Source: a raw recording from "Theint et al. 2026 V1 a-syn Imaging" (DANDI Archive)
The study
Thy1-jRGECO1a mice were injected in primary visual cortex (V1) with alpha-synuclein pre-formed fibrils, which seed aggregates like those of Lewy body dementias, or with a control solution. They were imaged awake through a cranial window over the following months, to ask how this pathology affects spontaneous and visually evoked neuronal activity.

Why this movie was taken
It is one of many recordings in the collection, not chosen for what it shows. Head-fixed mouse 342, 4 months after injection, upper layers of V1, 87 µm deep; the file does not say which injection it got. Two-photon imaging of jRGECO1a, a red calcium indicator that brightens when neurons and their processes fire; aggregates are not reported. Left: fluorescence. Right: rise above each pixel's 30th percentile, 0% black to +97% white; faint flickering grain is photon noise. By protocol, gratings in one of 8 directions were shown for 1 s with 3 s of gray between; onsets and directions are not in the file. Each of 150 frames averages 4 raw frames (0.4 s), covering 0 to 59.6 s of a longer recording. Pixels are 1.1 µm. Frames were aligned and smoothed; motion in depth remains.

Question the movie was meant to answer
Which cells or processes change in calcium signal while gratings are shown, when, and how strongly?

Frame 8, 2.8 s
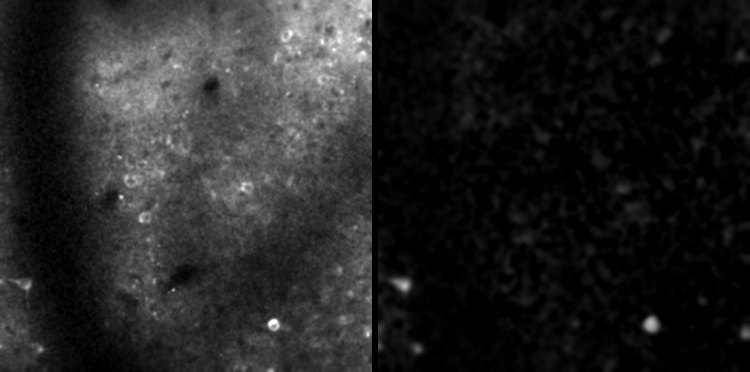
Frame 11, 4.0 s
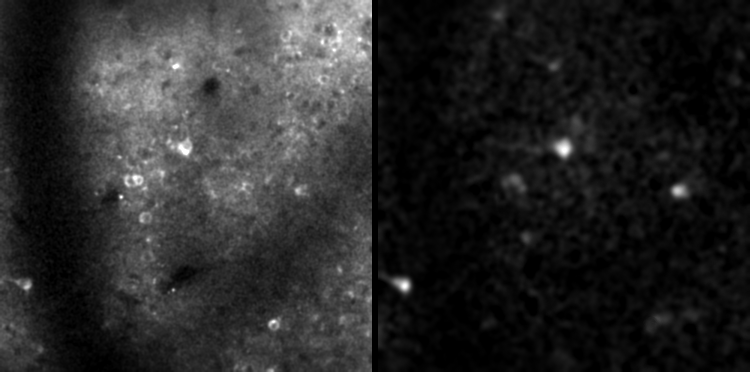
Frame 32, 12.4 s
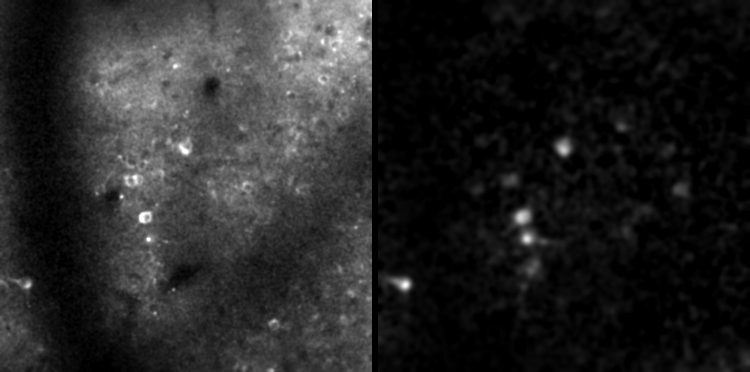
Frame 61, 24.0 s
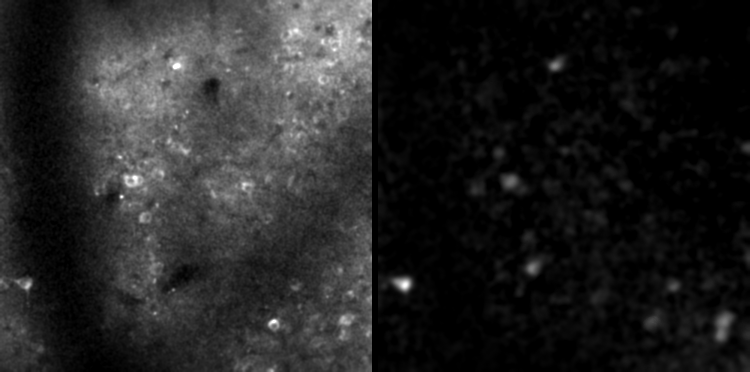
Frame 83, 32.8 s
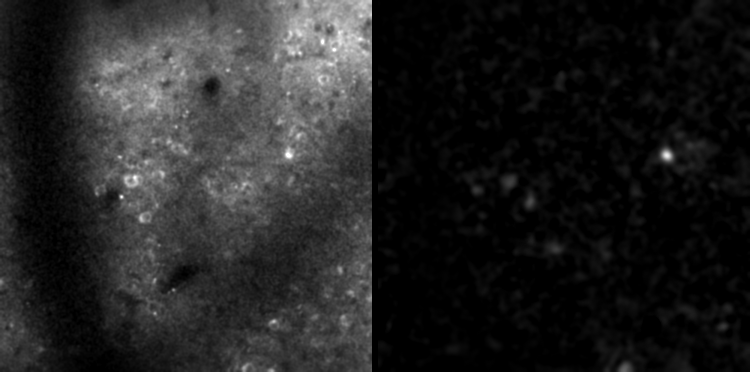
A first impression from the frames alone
A selective cell repeats its pattern of strong and weak responses eight gratings later. The cell is strong at about 2.4, 14.4, 26.4, 34.4, 46.4 and 58.4 s and much weaker in other cycles. Numbering the strong soma's rises 1 to 15, these are cycles 1, 4 and 7, then 9, 12 and 15, an exact match at a lag of eight (correlation 0.89 in my summary). Since eight directions were shown, a fixed stimulus order with a tuned cell explains it most simply. Three strong positions out of eight would mean broad or multi-peaked tuning, or adjacent directions scattered through a pseudo-random order. In several cycles it also peaks about 0.4 to 0.8 s after the strong soma, so it may be a slow or late responder. Only seven pairs of cycles can be compared.

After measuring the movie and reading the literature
Visual neurons repeat responses eight gratings later
One nerve cell in a mouse watching moving stripes repeats its pattern of strong and weak flashes eight presentations later, as do some other spots in the same field, which would be expected if eight directions were shown again and again in one order, although no record of that order was available.

The tests that would settle this could not be run: the stimulus log, the rest of the recording and the preprint's Methods were unavailable, and two of five grating movies do not show the repeat.

The observation itself is real. A soma beyond the large vessel fires to some gratings and hardly to others. Its six largest responses fall at cycles 1, 4, 7, 9, 12 and 15, with dF/F 0.9 to 1.65 against a quiet SD of about 0.03. All three possible strong pairs match at lag eight, and 7 of 7 pairs agree as strong or not strong. The correlation is 0.82 to 0.94 and survives neuropil subtraction and removal of any pair. Yet one cell noticed for its pattern is modest evidence: corrected over lags, p is 0.013 to 0.10, and lag 11 is as high on four pairs.

The rest of the field helps. With the target removed, 11 of 48 variable regions repeat at lag eight with r above 0.7, against 2.6 by chance and at most 2 at any other lag from 3 to 10. Their preferred positions differ, and the effect appears only in windows on the grating response, which a global arousal rhythm would not predict. Still, only 3 of 7 cycles can be matched to their correct partner from the population (p=0.053), and two positions show no repeat.

Population similarity peaks at lag eight in 3 of 5 grating movies, from 2 of 4 mice, and not significantly in the one spontaneous movie. By the count of regions only 2 of 5 pass. The two misses have weaker locking to the gratings, so low power and a shuffled order both remain possible there.

Averaging gives exactly ten frames per cycle and the baseline is constant, so processing cannot make an eight-cycle pattern; the excerpt only limits the number of pairs.

The best reading is that eight directions came in a repeating order in this movie and that this V1 neuron is selective, about 80%. That position means direction is inferred from the protocol. Strong responses at three of eight positions suggest broad, multi-peaked or noisy tuning, and which is untested. The slow-responder suggestion is not established at 0.4 s sampling against a clipped reference cell.

The nearest paper opened, PMC6181368, already shows direction-tuned Thy1-jRGECO1a neurons with eight gratings. What is left is a guess about presentation order, useful for reading files without a log, but ordinary as biology.

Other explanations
- Coincidence in one cell picked for its pattern, with directions shuffled in each block: about 8%. Corrected p for the cell alone is 0.013 to 0.10; the target-excluded tests argue against it in this movie. The two movies with no repeat would fit shuffled order.
- Arousal, locomotion or another slow fluctuation with a period near 32 s: about 5%. Population mean and trend were removed, regions differ in preferred position and the effect is confined to grating windows; behaviour is not in the file, so it is not excluded.
- Motion, focus or neuropil: about 1%. Shifts at most 0.2 px; ring signal far smaller than the soma, though it also repeats (r 0.70).
- Learned or entrained sequence activity independent of the current stimulus: about 1%. No significant lag 8 in the one spontaneous movie, which is a different month and depth.
- Processing: averaging of 4 raw frames gives exactly 10 frames per 4 s cycle, and the 30th-percentile baseline is one constant per pixel, so neither can create an eight-cycle pattern. The same processing gives no significant lag 8 in rec_16235970, rec_16236095 or rec_16235939. The excerpt does limit the test to seven pairs.

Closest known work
Nearest opened: PMC6181368 (passages read). Thy1-jRGECO1a mice, V1 layer 2/3, gratings in eight directions, single neurons with tuned responses. Same indicator, line type and stimulus class. Differs: anesthetized, no synuclein, known directions. What is left as new is only a blind inference that the order repeats in this file, a fact about the protocol rather than biology.
PMC7092962 (passages read): mouse V1 tuning by depth, mean bandwidth about 32 degrees in superficial layer 2; three strong directions of eight would be broader or more multi-peaked than that average.
PMC5955581 (not opened; abstract): tuned and untuned layer 2/3 V1 neurons on single trials.
PMC8643497 (passages read): seeded alpha-synuclein and cortical circuit dysfunction; the matches to my search words were only in references, so it does not bear on this.

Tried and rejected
Measurements that went against the reading or were not usable:
- Continuous lag analysis over all frames: no clean 32 s peak in main (top lags 41.6 and 29.6 s), in rec_16235828 top is 40.8 s; rec_16235962 tops at 31.6 s.
- Residual autocorrelation of whole traces: only a weak local bump at lag 8, also present in the spontaneous movie.
- Spontaneous movie at fixed phases: nominal p 0.014 to 0.105, six of ten below 0.05; not phase-specific, 0.11 after maximum over phases, 2 of 48 regions and 0 of 7 cycles matched.
- rec_16235962: significant at phases 4 to 9, a wider range than in main.
- Median lag-8 r in rec_16235828 is 0.00, so the repeat there is carried by a minority.
- Cycle identification 3 of 7 in main, p=0.053.
- Direction order from similarity between positions: too weak.
- The misses have lower 4 s locking (power ratio 2.6 and 1.9 against 3.7 to 6.8 in the three supporting movies; spontaneous 0.6). This fits low power but does not show it. rec_16236095 instead has higher values at lag 6.
- Bright soma and its neighbour (lag-8 r 0.72 to 0.74): respond to every grating and drift, not used as evidence.

